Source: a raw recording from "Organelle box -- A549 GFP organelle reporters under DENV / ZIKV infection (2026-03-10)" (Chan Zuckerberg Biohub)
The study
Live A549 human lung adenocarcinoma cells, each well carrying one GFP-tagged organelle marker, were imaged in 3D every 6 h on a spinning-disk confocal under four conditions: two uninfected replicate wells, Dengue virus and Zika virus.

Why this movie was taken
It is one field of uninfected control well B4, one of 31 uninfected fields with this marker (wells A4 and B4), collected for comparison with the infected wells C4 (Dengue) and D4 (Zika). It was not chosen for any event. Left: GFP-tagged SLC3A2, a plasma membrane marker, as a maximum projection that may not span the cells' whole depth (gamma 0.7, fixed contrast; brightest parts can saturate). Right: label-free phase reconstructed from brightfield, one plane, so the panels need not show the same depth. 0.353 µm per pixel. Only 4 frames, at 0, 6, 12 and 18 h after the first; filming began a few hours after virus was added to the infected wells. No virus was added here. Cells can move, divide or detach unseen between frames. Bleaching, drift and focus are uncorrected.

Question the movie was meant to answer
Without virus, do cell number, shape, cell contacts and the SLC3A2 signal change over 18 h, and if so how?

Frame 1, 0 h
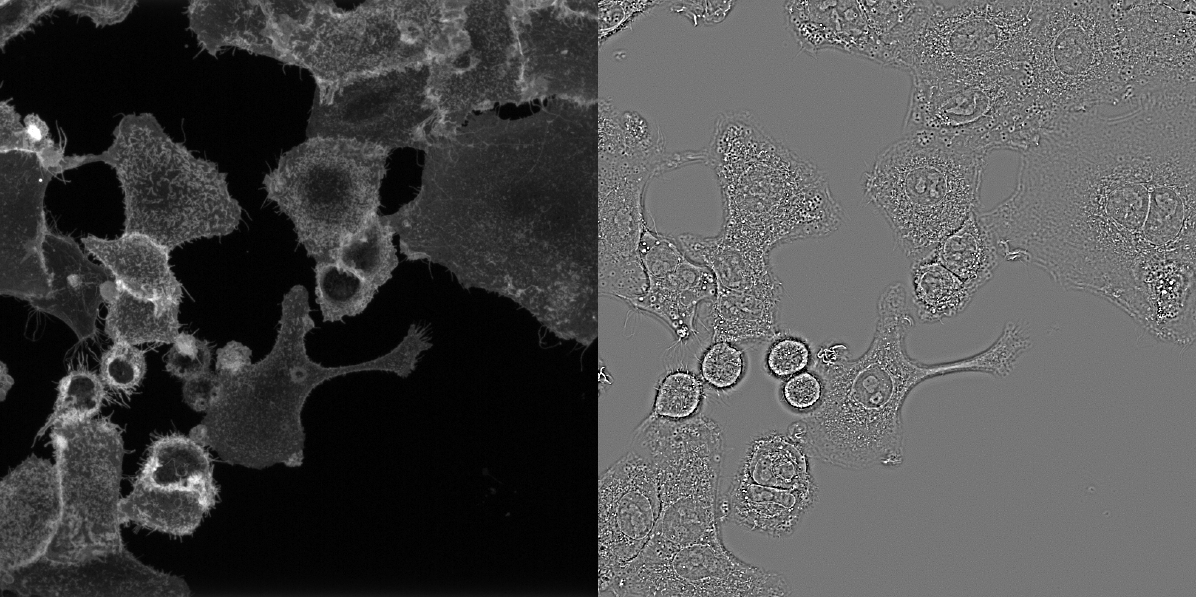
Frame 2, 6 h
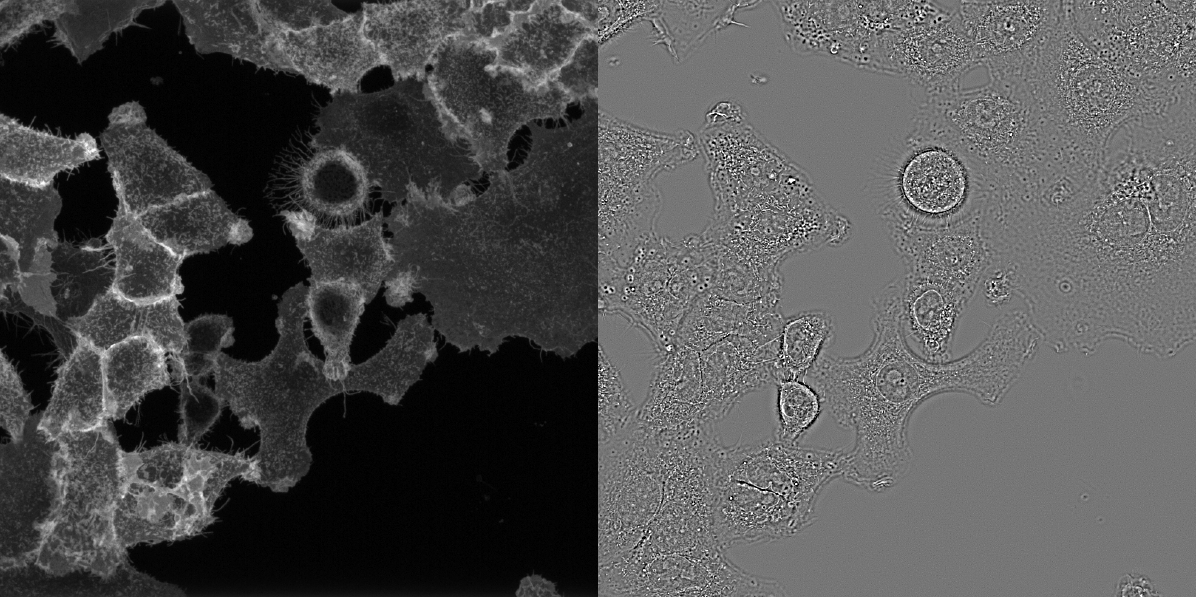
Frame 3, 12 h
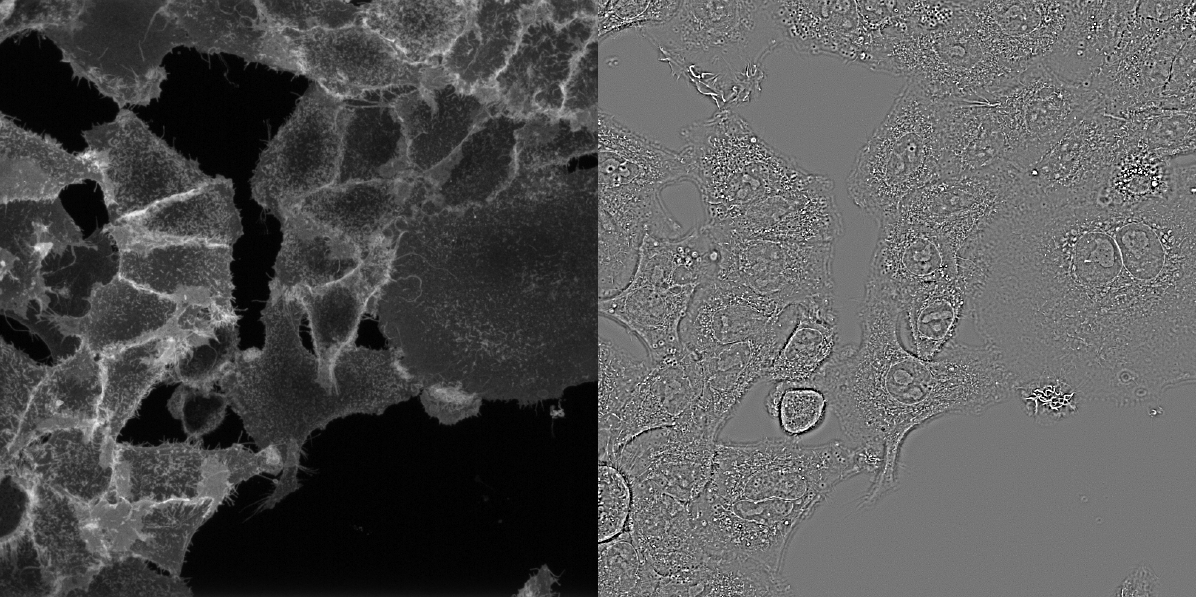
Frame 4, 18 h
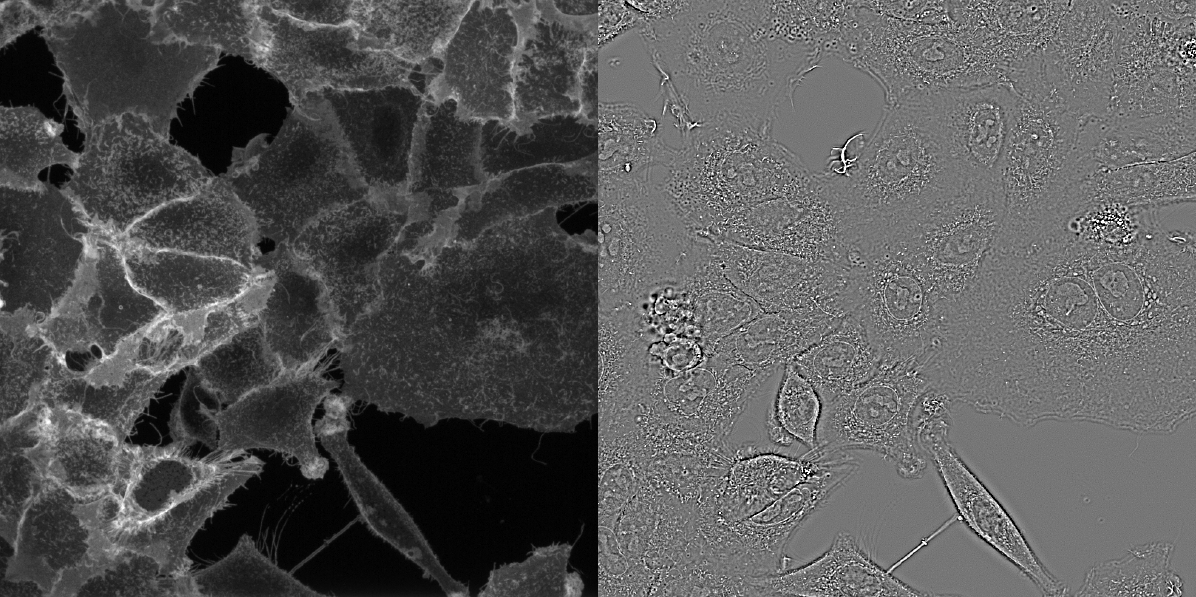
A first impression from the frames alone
A giant, probably binucleate cell keeps two adjacent nuclei while crawling into open substrate. Two nuclei stay side by side with no SLC3A2 border between them, while the free front advances about 37 µm over 18 h. A cell just out of mitosis would normally separate its daughters well within this time, so failed cytokinesis or fusion is more likely than a late division. The cell is not arrested in movement: it is one of the field's main gap closers. Its sparse, dotted SLC3A2 could reflect membrane spread thinly over a large area or low expression. Such a cell in a control well matters because it could be mistaken for virus-induced fusion in the infected wells.

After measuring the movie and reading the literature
Giant two-nucleus lung cells in uninfected wells
In two uninfected wells of lung cancer cells we saw four very large, thin, dim cells that each held two nuclei lying side by side, and one of them crawled about 37 micrometres in 18 hours, so such a cell is not by itself a sign of virus-induced fusion.

What could not be tested comes first: there is no DNA dye, no z-stack and no second membrane marker, and the cell was already in this state at the first frame. Its ploidy and origin are therefore inference.

The very broad, dim cell holds two nuclei in 4 of 4 frames. Each has its own outline and nucleoli, so a single lobed nucleus is unlikely. A bright phase line marks their contact until 12 h; at 18 h the outlines touch or overlap, which looks like two envelopes pressed together rather than a wall (inference).

Is there a membrane between them? The SLC3A2 peak at the contact was 1.25 to 1.85 times the ends. One frame lay well inside the cell's own texture, two just under its upper limit and one above it. Ten visible borders had a median of 3.56, but two were as weak as the giant cells. A typical border is excluded; a weak one is not. The maximum projection could help to hide one, although it cannot have made the nuclei, which are seen in single-plane phase.

The nuclear pair moved about 37 µm, nearly all after 6 h. The usable front columns advanced 26 to 47 µm, and the rear followed by eye. Drift was poorly measured; its largest estimate is about 4.5 µm, leaving about 33 µm. This one cell crawled as a whole.

Four similar cells appear in 3 of 5 other movies: three in the other control well and one in a Dengue field, there from its first frame. None was clear in the other two movies. So 4 of 5 such cells were in wells without virus. Virus is not required for them; whether it changes their number was not tested.

One of the five counts against a lasting binucleate state. Its touching nuclei were about 49 µm apart by 18 h, with the link hidden. It may have been pulled apart, divided unseen, or been two flat cells all along. This weakens the reader's argument that daughters would already have separated, and I put a single binucleate cell at about 85%. Failed cytokinesis is favoured over fusion only by general knowledge.

The nearest paper opened, PMC6199859, shows flat giant multinucleate A549 cells after staurosporine; PMC5923373 states that tumour lines contain giant cells (abstract). What remains is a modest control warning. A DNA dye, a lipid dye and a blinded count over all 31 control and 32 infected fields would settle it.

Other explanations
1. Fusion: about 25% overall. Would give the same picture; no fusion was seen in the 6 movies, but 6 h gaps could hide it.
2. Two flat daughters or overlapping cells with a weak SLC3A2 border: about 13%. For: 2 of 10 real borders were as weak, the 18 h value exceeded the null, and 1 of 5 giant pairs came apart. Against: the phase line is confined to the nuclear contact, the free edge is continuous, and the nuclei co-migrate.
3. One lobed nucleus: about 2%. Against: separate outlines in 4 of 4 frames.
4. Stage drift: at most about 4.5 of 37 µm by the largest, unreliable estimate.
5. Projection or excerpting: the nuclei are seen in single-plane phase, so the GFP projection did not create them. The projection could hide a weak upright membrane in top and bottom surface texture, or merge stacked flat cells, so it could contribute to the missing border. Four frames 6 h apart can hide a division or fusion.
6. Dim from thin spreading or from low expression: cannot tell.

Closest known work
Nearest opened: PMC6199859 (passages read): A549 cells become flat, giant and often multinucleate under staurosporine. Same line and shape; differs in being drug-induced, with a significant multinucleate fraction reported in treated but not untreated cultures. Left over here: a few such cells in untreated wells, one followed while crawling, which is a small addition to a known cell type.
PMC9101266 (passages read): giant/multinucleate fractions of sorted A549 cells around irradiation; no crawling. PMC5923373 (opened; abstract): states that tumour-derived lines contain polyploid giant cells, often multinucleate; the passages read do not cover A549 or migration. PMC4910772 (passages read): impaired cytokinesis by nanotubes gives binucleate MDA-435 cells; virtually no multinucleate cells in controls. PMC554097 (passages read): drug-made binucleate fibroblasts, cell-cycle progress only. PMC11755469 (passages read): neighbouring mononucleate cells can be miscounted as binucleate, as in rival 2. PMC5303270 (abstract only): Zika alters centriolar foci and spindle position; not this phenotype.

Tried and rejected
A first, narrow unsmoothed border test gave giant-cell values 1.01-2.47 (2.47 in the main cell at 18 h) against controls 1.82-12.99; I replaced it after seeing this with a smoothed, wider test and a random null, in which the 18 h value remained the highest. The null was run only in the main cell, and the Dengue cell had no border test. Automatic outlines merged neighbours and were discarded. Front tracing failed at x=570, and the second version failed at most columns at 18 h. Phase registration gave meaningless shifts; one drift script crashed. Frequency in infected versus control wells was not counted. No further analysis was run after the request to check the report, because the call limit was reached.

